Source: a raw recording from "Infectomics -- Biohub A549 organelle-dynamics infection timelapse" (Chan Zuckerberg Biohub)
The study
The archive collects long 3D timelapses of living A549 human lung adenocarcinoma cells carrying fluorescent reporters, uninfected or infected with Zika or dengue virus, imaged on a combined label-free and light-sheet microscope. With this marker there are 45 dengue fields and 9 uninfected control fields.

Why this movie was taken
It is one field of many, not chosen for what it shows, and may be uneventful. Dengue virus was given at MOI 5. Left panel: fluorescence, green = TOMM20 (mitochondria), magenta = pAL40 (viral infection reporter). The record does not describe pAL40's design; from general knowledge, such sensors are anchored in the endoplasmic reticulum and move to the nucleus when cut by the viral protease. Right panel: label-free phase of the same field, one plane. 67 frames, 30 min apart, 4 to 37 h after infection; 0.227 µm per pixel. Frame 37 is empty (black) and frame 48 has no phase image. Fluorescence is a projection that may not span the whole cell depth, shown with fixed contrast and gamma 0.7; bright parts can saturate. Bleaching, drift and focus are uncorrected.

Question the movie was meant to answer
Do the reporter's location and brightness, the mitochondria, and cell shape, number or survival change over time after dengue exposure, and if so when and in which cells?

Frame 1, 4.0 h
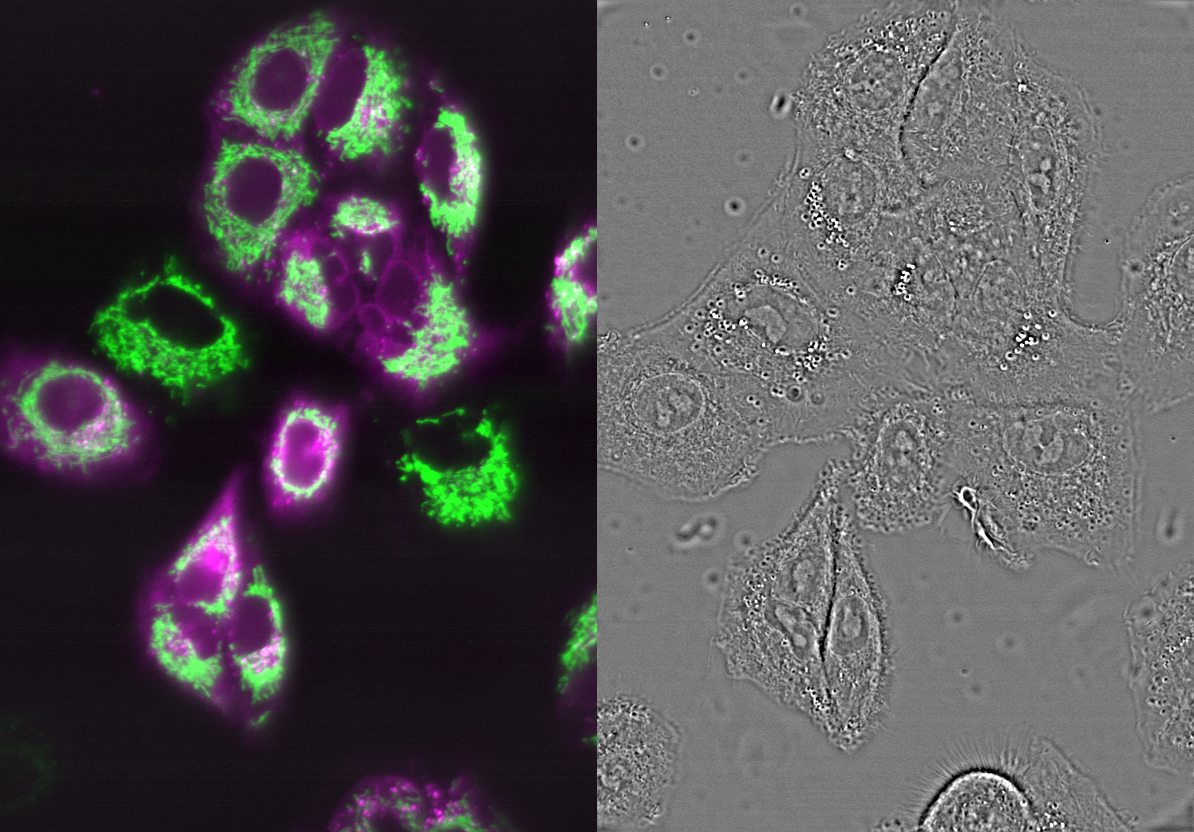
These A549 lung epithelial cells are being watched for the moment dengue takes over their cytoplasm. TOMM20 marks the outer mitochondrial membrane, so it outlines the network that supplies ATP and hosts MAVS antiviral signalling. Dengue is known to enter by endocytosis and translate its RNA at the endoplasmic reticulum, where its NS2B-NS3 protease matures the viral polyprotein. If pAL40 works like similar sensors, that protease would release it from ER membranes into the nucleus.

At 4 h the cells look mostly healthy and give little sign of reporter cleavage, as expected before much viral protein accumulates. Most hold pAL40 in the cytoplasm and around dim nuclei, with thin rims in the central cluster that are probably nuclear envelopes, some small or lobed. One compact cell and one spindle-shaped neighbour have strong signal over or beside the nucleus; early cleavage is possible, but high expression or overlying ER in the projection could look the same. Two cells have mitochondria but almost no pAL40, so they cannot report infection either way.

Mitochondria form dense perinuclear networks, often polarised to one side. Phase shows spread cells with clear nucleoli and, in some, refractile granules, probably lipid droplets or vesicles. One cell at the lower edge is rounded with retraction fibres, perhaps dividing.

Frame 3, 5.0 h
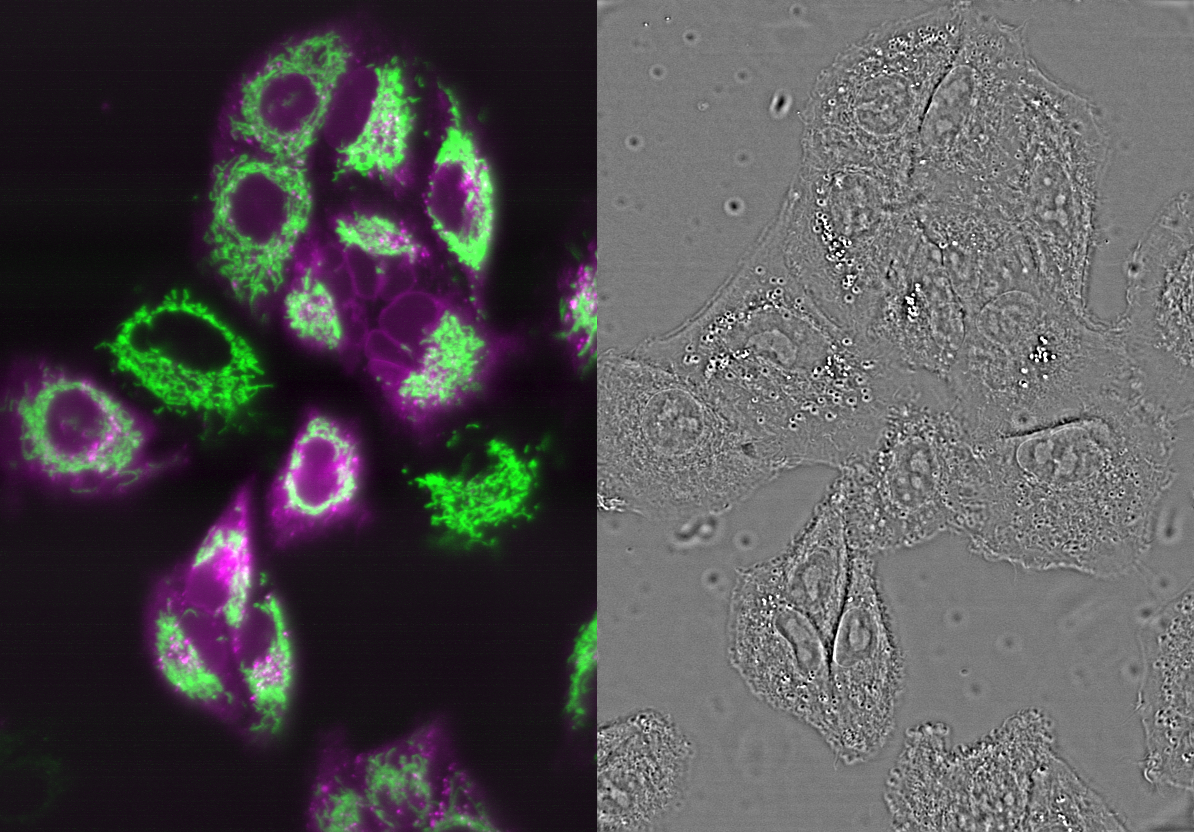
The dengue-exposed cells are still moving and remodelling normally, with no convincing spread of protease activity. The pAL40-positive nuclei show no progressive gain. In the compact cell, the signal over the nucleus softens as its cytoplasm spreads, and in the spindle-shaped neighbour the bright patch stays beside the nucleus. That weakens early cleavage and favours high expression or overlying perinuclear membranes. Elsewhere nuclei remain dim, and rims around the large and small lobes persist in the central cluster, consistent with uncut sensor in ER and nuclear envelope. An hour is short, so infection is not excluded.

At the lower edge, the domed cell with retraction fibres is gone within 30 min, and flat, ruffled cytoplasm with networked mitochondria now lies there. It probably respread, perhaps after mitosis, though a neighbour could have advanced over the spot, and no division was seen. The pAL40-negative cell nearby loses one edge fold and forms another by its nucleus, probably actin-driven ruffling. Mitochondria shift with their cells but stay tubular, without obvious fragmentation.

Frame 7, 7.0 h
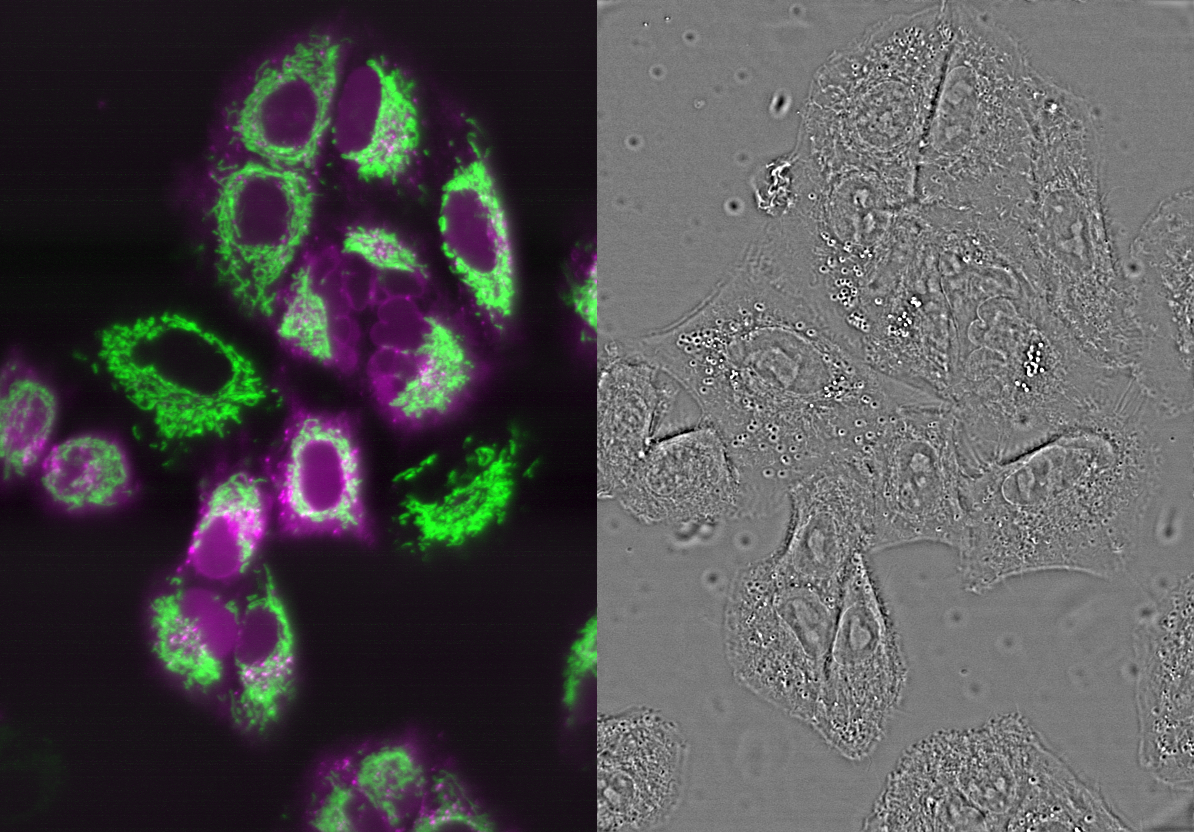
One cell at the left margin completes mitosis, so dengue exposure has not stopped it cycling. It is spread at 6.0 h, rounded with retraction fibres at 6.5 h, and two daughters by 7.0 h. Rounding probably reflects loosened adhesions and cortical actomyosin tension. Both daughters inherit mitochondria and pAL40 and are already flattening in phase. The same sequence makes mitosis a plausible explanation for the earlier domed cell, though its division was still not seen.

pAL40 now fills the nuclei of the compact cell, the spindle-shaped cell and one cell below it more smoothly, but only the last brightens, by about a quarter. The compact cell's nuclear signal falls by about a quarter as overlying perinuclear signal clears, and the spindle-shaped cell's is flat from 6.0 h. Early cleavage is therefore possible in the cell below and unproven in the other two; sustained nuclear gain is needed.

In the central cluster, rims still outline clustered lobes that match a lobed nucleus in phase, supporting nuclear envelope. Mitochondria stay tubular and reshape with their cells.

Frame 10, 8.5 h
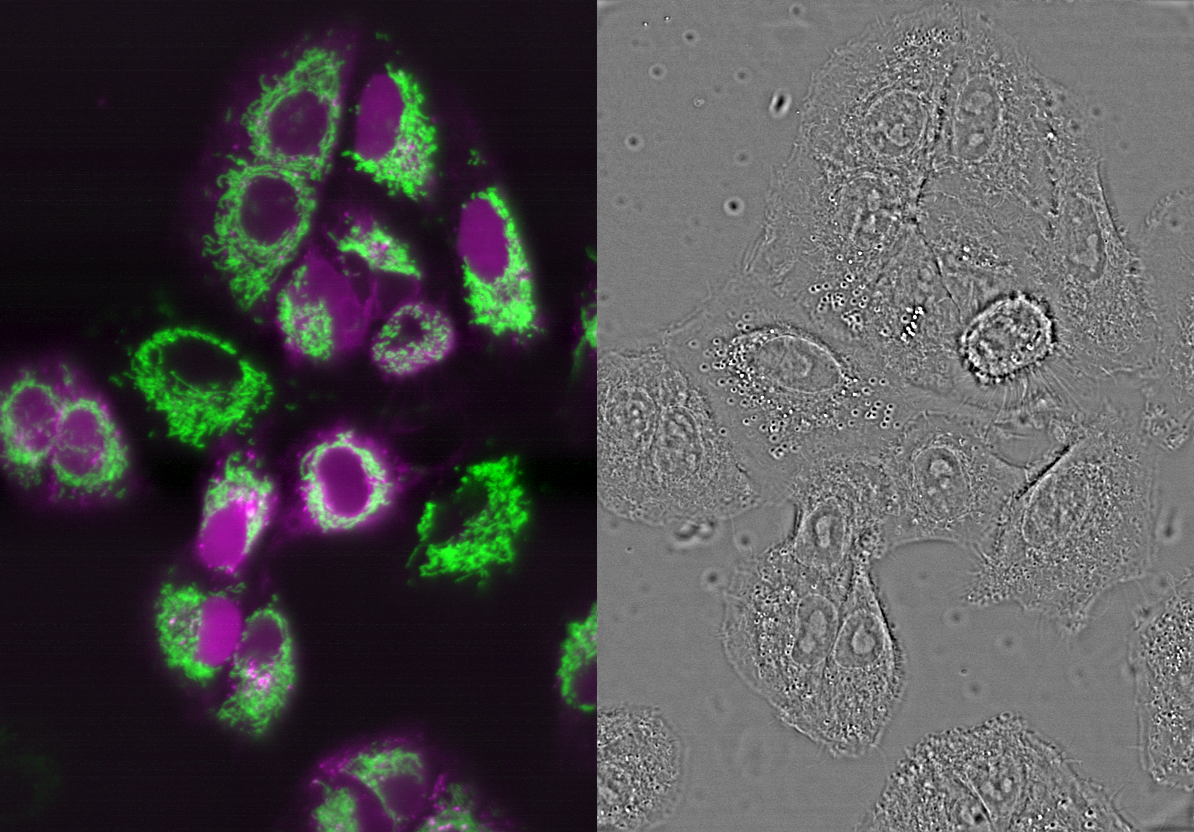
Viral protease activity now looks likely in a subset of cells, because pAL40 keeps accumulating in their nuclei. The spindle-shaped cell and the one below it brighten stepwise from 7.0 to 8.5 h, the elongated cell at the cluster's right edge goes from a dim nucleus to an evenly filled one, and its upper neighbour follows more weakly. None of these cells divides, which favours cleavage and import, though changing depth could contribute. The compact cell is not among them: despite its bright cytoplasmic pAL40, its nuclear signal drifts down by almost a fifth, so high expression and overlying ER remain the better reading there. The two upper-left cells stay dim, so infection is probably asynchronous. Mitochondria in the brightening cells remain tubular, so no gross network damage accompanies this stage.

In the central cluster, the cell with the lobed nucleus rounds up abruptly between 8.0 and 8.5 h, leaving retraction fibres as its mitochondria draw into a compact ring of short pieces. Mitotic entry is likely, but early death is possible; no division is visible yet. The left-hand daughters have respread side by side.

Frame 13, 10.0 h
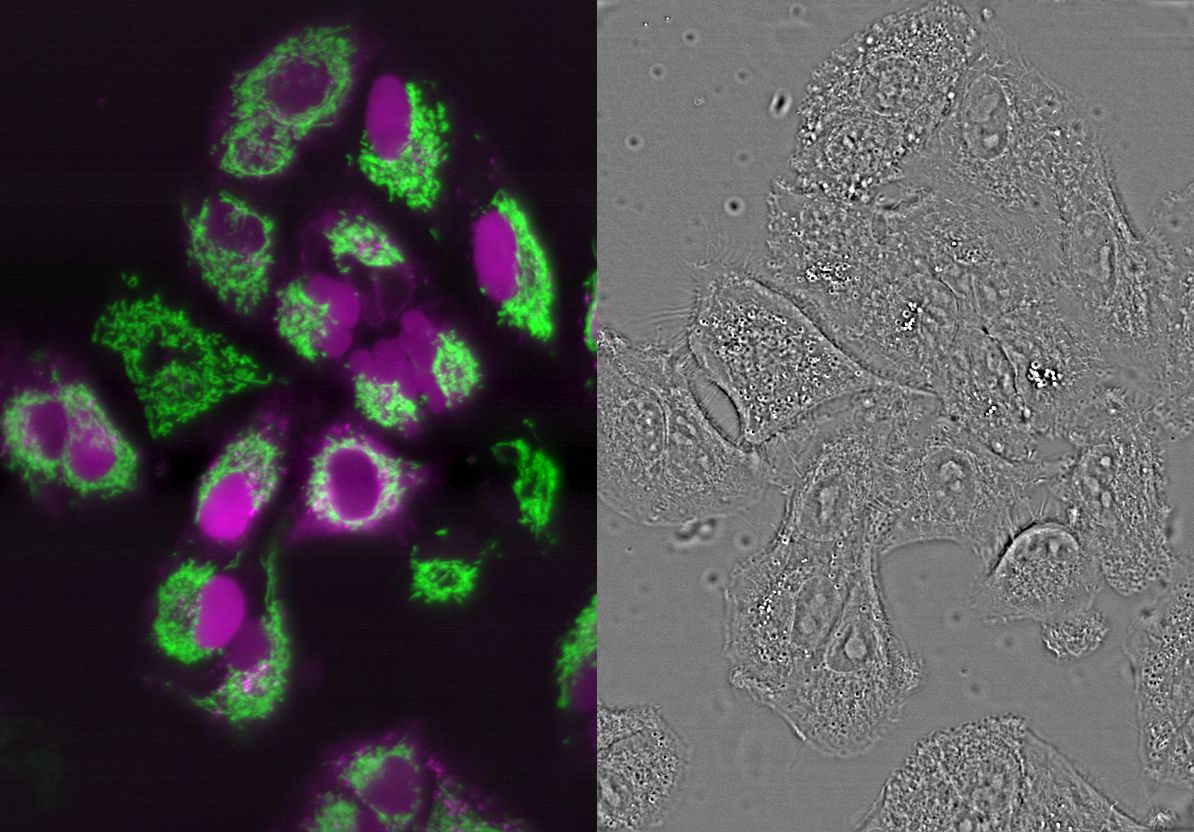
Three cells complete division in this interval, so early dengue exposure still permits mitosis. The cell that rounded in the central cluster yields two daughters by 9.0 h, which rules out the death I left open at 8.5 h. The pAL40-negative cell at lower right rounds at 9.0 h and is two by 9.5 h. The lower of the two upper-left cells goes from spread to paired rounded daughters between 9.0 and 9.5 h, and these are flattening by 10.0 h. All daughters inherit networked mitochondria.

Protease cleavage is best supported in cells that do not divide: the spindle-shaped cell, the elongated cell and its upper neighbour all keep gaining nuclear pAL40. It also fills the lobed nuclei of the central daughters and strengthens in the cluster's left cell, but envelope breakdown and reassembly could redistribute soluble sensor in the daughters. The left-hand daughters show no clear gain, and a neighbouring cluster nucleus still shows only rims, consistent with uneven infection.

The left-centre pAL40-negative cell abruptly retracts at 10.0 h, and mitochondria cover its former nuclear gap. Mitotic entry is possible, but contraction alone could explain it.

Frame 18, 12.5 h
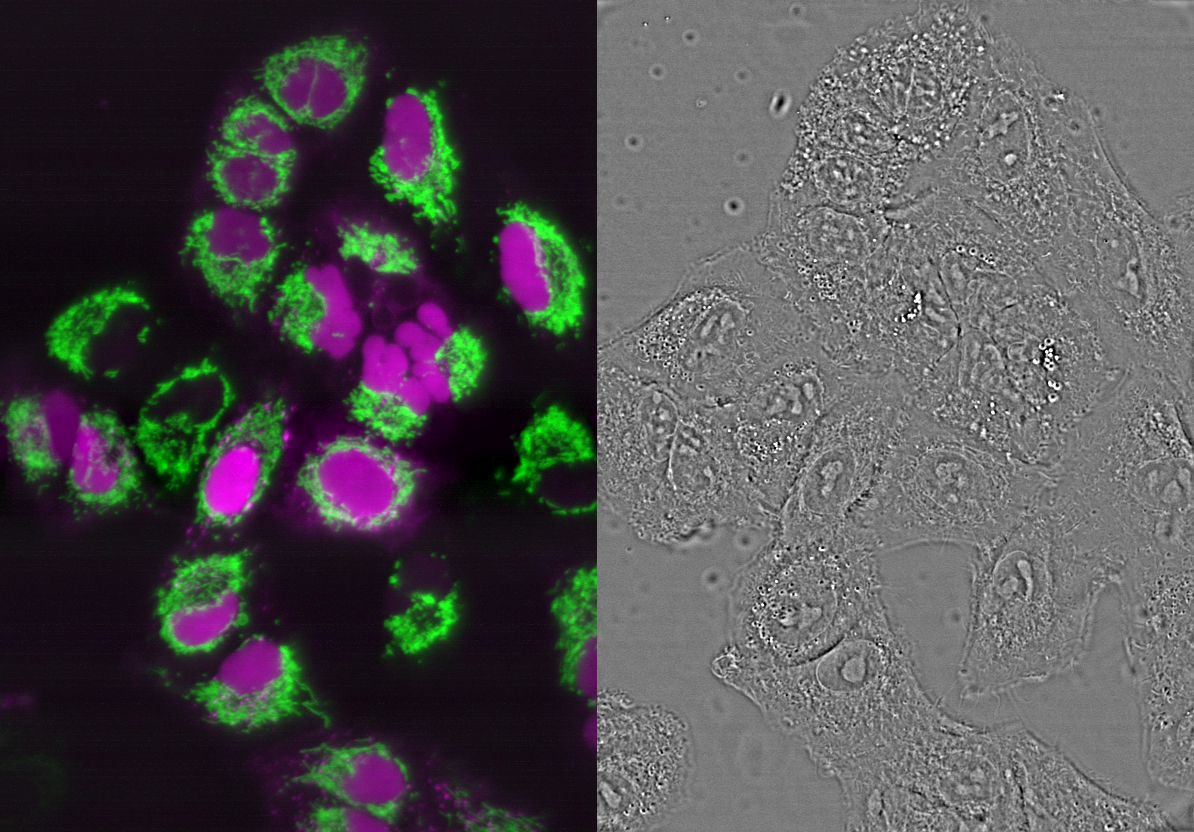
Dengue protease activity now has its clearest support in the compact cell. Without dividing, it brightens its nucleus from 10.0 to 12.5 h while its cytoplasmic pAL40 halo fades, as expected if sensor is cut from the ER and imported. The spindle-shaped neighbour keeps the brightest nucleus. The upper-left nuclei, dim at 10.0 h, also fill gradually; because some of these cells recently divided, reassembly could contribute. One central-cluster nucleus still shows only rims.

Mitosis continues. The left-centre pAL40-negative cell rounds at 10.5 h and is two daughters by 11.0 h, so its retraction was mitotic entry. The uppermost cell rounds at 11.0 h and has divided by 11.5 h. Three nuclear compartments now occupy the area, two abutting within one mitochondrial ring, so a lobed nucleus, incomplete cytokinesis or multipolar division is possible.

The central daughters' nuclei become finger-like, probably an inherited lobing defect rather than a viral effect, since the mother was lobed too. Mitochondria remain networked, with no obvious death.

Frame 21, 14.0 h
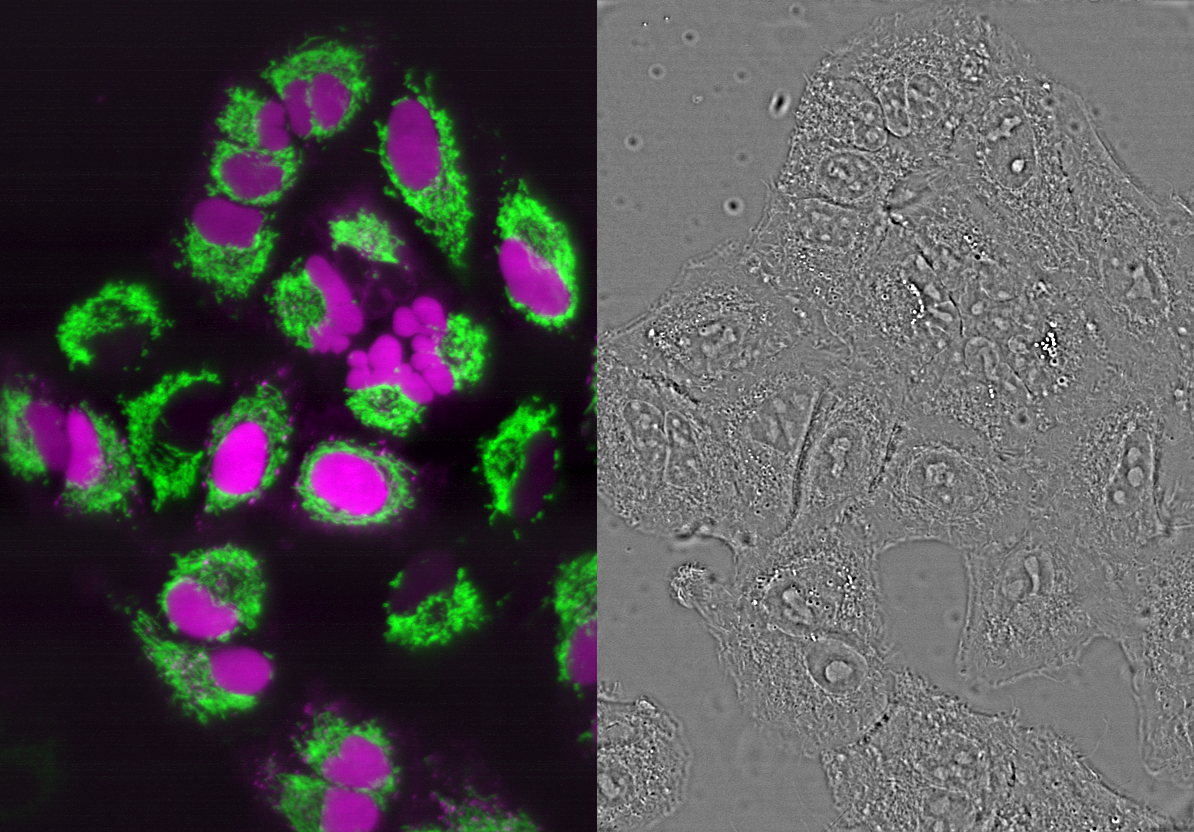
Dengue protease activity appears to be rising fastest in the compact cell, whose nucleus gains pAL40 at every step from 12.5 to 14.0 h and now rivals the spindle-shaped neighbour's. Its remaining cytoplasmic halo shrinks to scattered puncta, and because it never divides, continued cleavage and nuclear import explains this better than mitotic mixing. The puncta may be residual ER sensor or degradative vesicles. The spindle-shaped cell's nucleus is near display saturation, so further gain there would be hidden.

The upper-left nuclei fill only modestly, while one central-cluster nucleus still shows rims alone, so responses remain uneven. Two cells I called pAL40-negative have faintly filled nuclei, suggesting weak expression rather than complete absence; infection there remains uncertain.

The central daughters' nuclear fingers become more rounded, separate-looking lobes that retain pAL40, so their envelopes probably remain intact. The uppermost cells flatten, but two nuclear compartments still abut within one mitochondrial ring. No new division or death occurs, and mitochondria around the brightest nuclei remain networked despite the strong reporter response.

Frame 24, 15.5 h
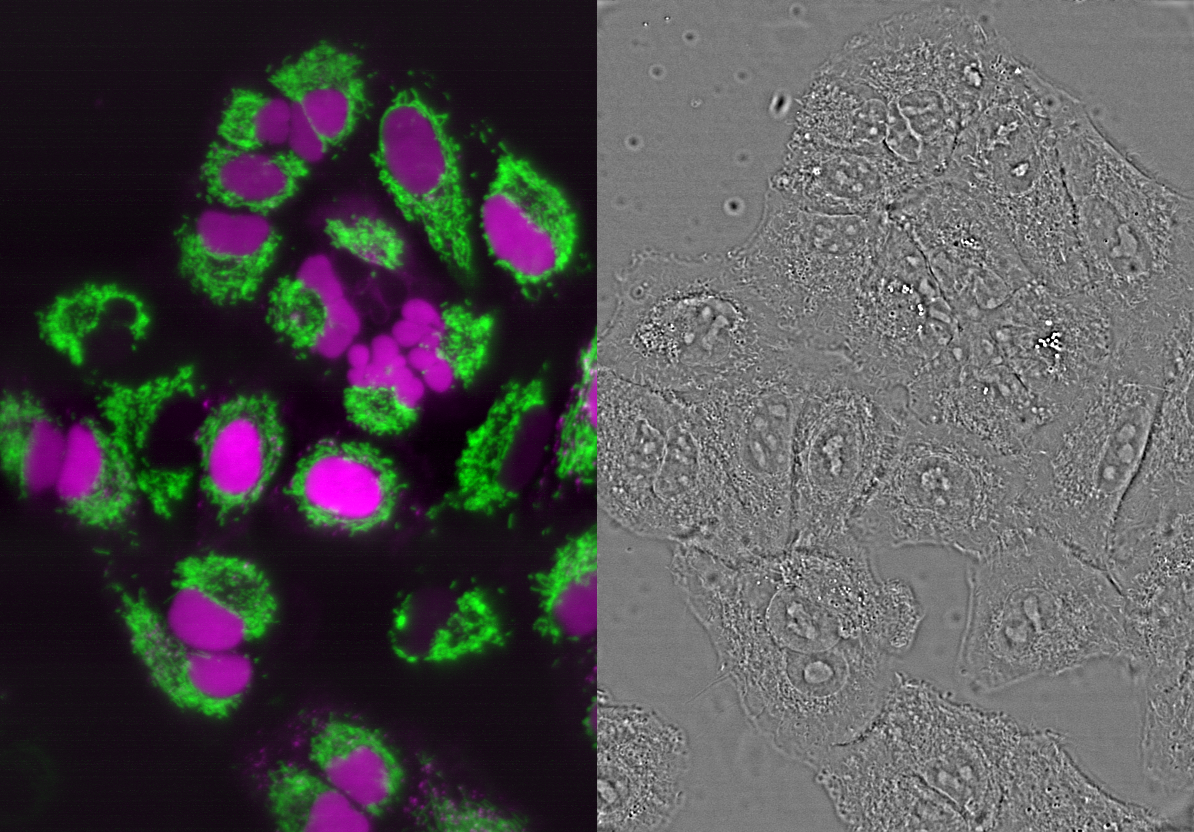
The compact cell is still moving pAL40 from cytoplasm to nucleus. Its cytoplasmic halo falls by about half from 14.0 to 15.5 h, leaving sparse puncta, so cleavage and import probably continue; its nucleus has reached display saturation, so its apparent plateau cannot be trusted. The spindle-shaped cell's nucleus is not saturated and stays level or slips slightly, which is better evidence that its cleavable sensor is nearly exhausted. That need not mean protease activity has stopped. The upper-left nuclei stay moderate, the right-hand and lower-right weak expressers stay dim, and one central-cluster nucleus still shows only rims.

The central daughters' nuclei keep deforming without losing pAL40: rounded lobes lengthen into fingers at 15.0 h, then round again by 15.5 h. My 14 h account of progressive separation was therefore too strong; probably flexible, connected lobes are being pushed by the cytoskeleton.

Below the spindle-shaped cell, two neighbours draw together until their nuclei nearly touch, and one extends a ruffled lamella into the cell-free gap. The right-hand weak expresser's mitochondria stretch along its elongated nucleus. Networks survive, with no division or death evident.

